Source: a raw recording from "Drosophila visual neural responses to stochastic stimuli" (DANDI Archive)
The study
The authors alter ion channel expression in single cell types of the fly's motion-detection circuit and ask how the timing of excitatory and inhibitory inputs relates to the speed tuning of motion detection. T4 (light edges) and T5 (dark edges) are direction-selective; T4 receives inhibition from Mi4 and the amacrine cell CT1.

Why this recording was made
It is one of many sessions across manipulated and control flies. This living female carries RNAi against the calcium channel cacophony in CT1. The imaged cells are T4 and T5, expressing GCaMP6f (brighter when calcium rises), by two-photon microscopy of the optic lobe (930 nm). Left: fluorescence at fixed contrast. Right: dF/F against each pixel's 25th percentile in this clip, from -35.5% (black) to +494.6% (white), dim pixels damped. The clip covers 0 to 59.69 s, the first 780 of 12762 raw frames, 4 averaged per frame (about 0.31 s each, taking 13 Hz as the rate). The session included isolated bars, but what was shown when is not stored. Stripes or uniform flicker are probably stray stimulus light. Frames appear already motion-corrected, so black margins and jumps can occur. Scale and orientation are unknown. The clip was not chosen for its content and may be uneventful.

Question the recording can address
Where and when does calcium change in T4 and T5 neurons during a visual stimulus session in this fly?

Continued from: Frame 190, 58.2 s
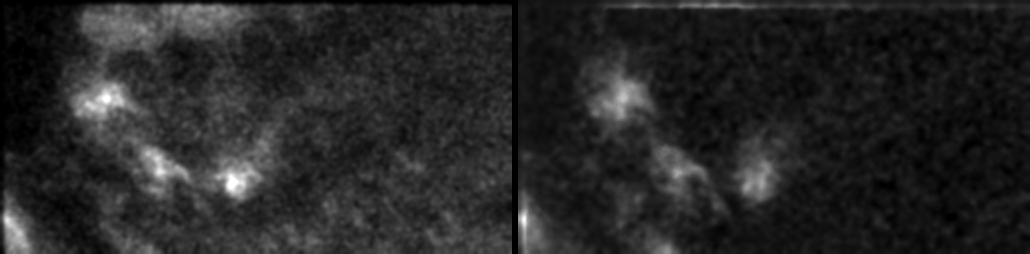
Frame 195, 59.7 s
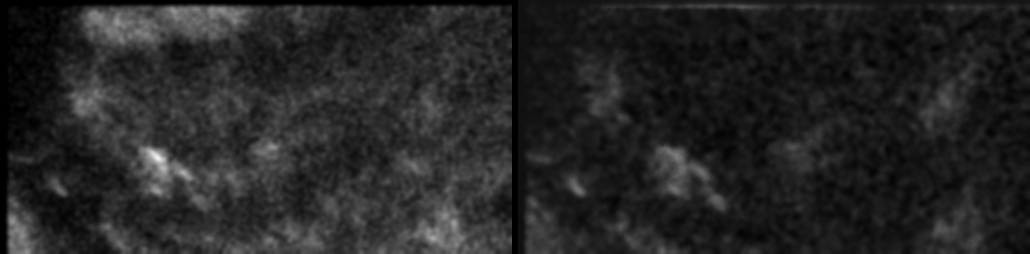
The T4/T5 cells pass this last wave inward along the arc while the outer group falls silent. At 58.5 s the inward cluster is still strong and calcium extends from it along an oblique band of processes. By 58.8–59.1 s the cluster is fading and the band's inner part carries the remaining signal, which shrinks to a faint patch by 59.7 s. This ordered handover within about a second strengthens the moving edge or bar reading.

The outer group drops nearly to baseline by 59.4 s, yet the group on the old oblique segment and its trailing process stay raised, as there before, so longer drive or slower clearance probably recurs in these processes. Across the neuropil, weak patches build from about 59.1 s, perhaps cells viewing a later stimulus position. At 59.7 s the outer group faintly returns as a short process and thin line appear beyond it; their abrupt appearance suggests a focus shift could contribute. A CT1 effect still cannot be judged without controls.

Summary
T4 and T5 dendrites combine excitation and inhibition from neighbouring visual points, so calcium rises when change, especially motion in a preferred direction, reaches their receptive fields. Here activity came in brief, local waves separated by quiet. A cluster active at 0 s gave way to an oblique chain at 0.3–0.6 s, then silence. Two waves followed at about 8.3–11.1 s and 11.1–13.2 s, both passing inward, and a group on the opposite side peaked at 14.5 s. Further waves came at about 23.7–28 s, 32.3–36 s, 46.2–50.8 s and 56.9–59.7 s. The 32.3 s response began on one side, then swept inward and back outward on the other; the 46.2 s wave also swept outward. Most processes recovered within seconds, but some stayed raised longer, notably one oblique segment from 34.8 to about 45 s. Five other flies, three of them genetic controls, were active at largely the same clip times, so a shared moving stimulus explains the waves far better than spontaneous activity.

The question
The movie answers this partly. It shows well where and when calcium rises: in small, changing sets of T4/T5 processes along an arc, in compact clusters inside it, in separate patches and in the corner tissue. The clearest inward handovers are at 11.4–12.6 s and 57.8–59.1 s, and the clearest outward ones at 34.5–35.7 s and 46.5–48.0 s. Without stimulus records, these waves cannot be assigned to particular bars or speeds. T4 and T5 cannot be separated with certainty, nor dendrites from axon terminals. The movie cannot show what cacophony knockdown in CT1 does, because it has no measure of CT1 release and these few differently placed fields are not a matched comparison.

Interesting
1. Waves crossed the near side in both directions: inward at 8.9–10.5, 11.4–12.6 and 57.8–59.1 s, outward at 34.5–35.7 and 46.5–48.0 s. Other flies, including controls, reversed at the same clip times. I am confident of the order and fairly confident that the stimulus reversed. Aligning frames to stimulus times, and asking which processes respond on each pass, would show direction selectivity.

2. The corner tissue rose with the waves at 8–12, 33–36 and 57–58 s but hardly at 24–26 or 46–50 s. Faint background light, probably from the screen, rose in the first set and fell in the second. The corner might hold T4 dendrites answering brightening only. The pattern is clear; the identity is a guess. Bright and dark edges with T4-specific labelling would test it.

3. Signal outlasted neighbouring activity around the same oblique processes (12.9–14.2, 34.8–45.5, 59.4–59.7 s). The surrounding texture stayed in focus at 39.5–45 s, so continued input or slow clearance is more likely than drift. Sustained patches covered more area here than in two genetic controls, but varied widely between flies, so a CT1 effect is untested. Matched fields in many knockdown and control flies would decide.

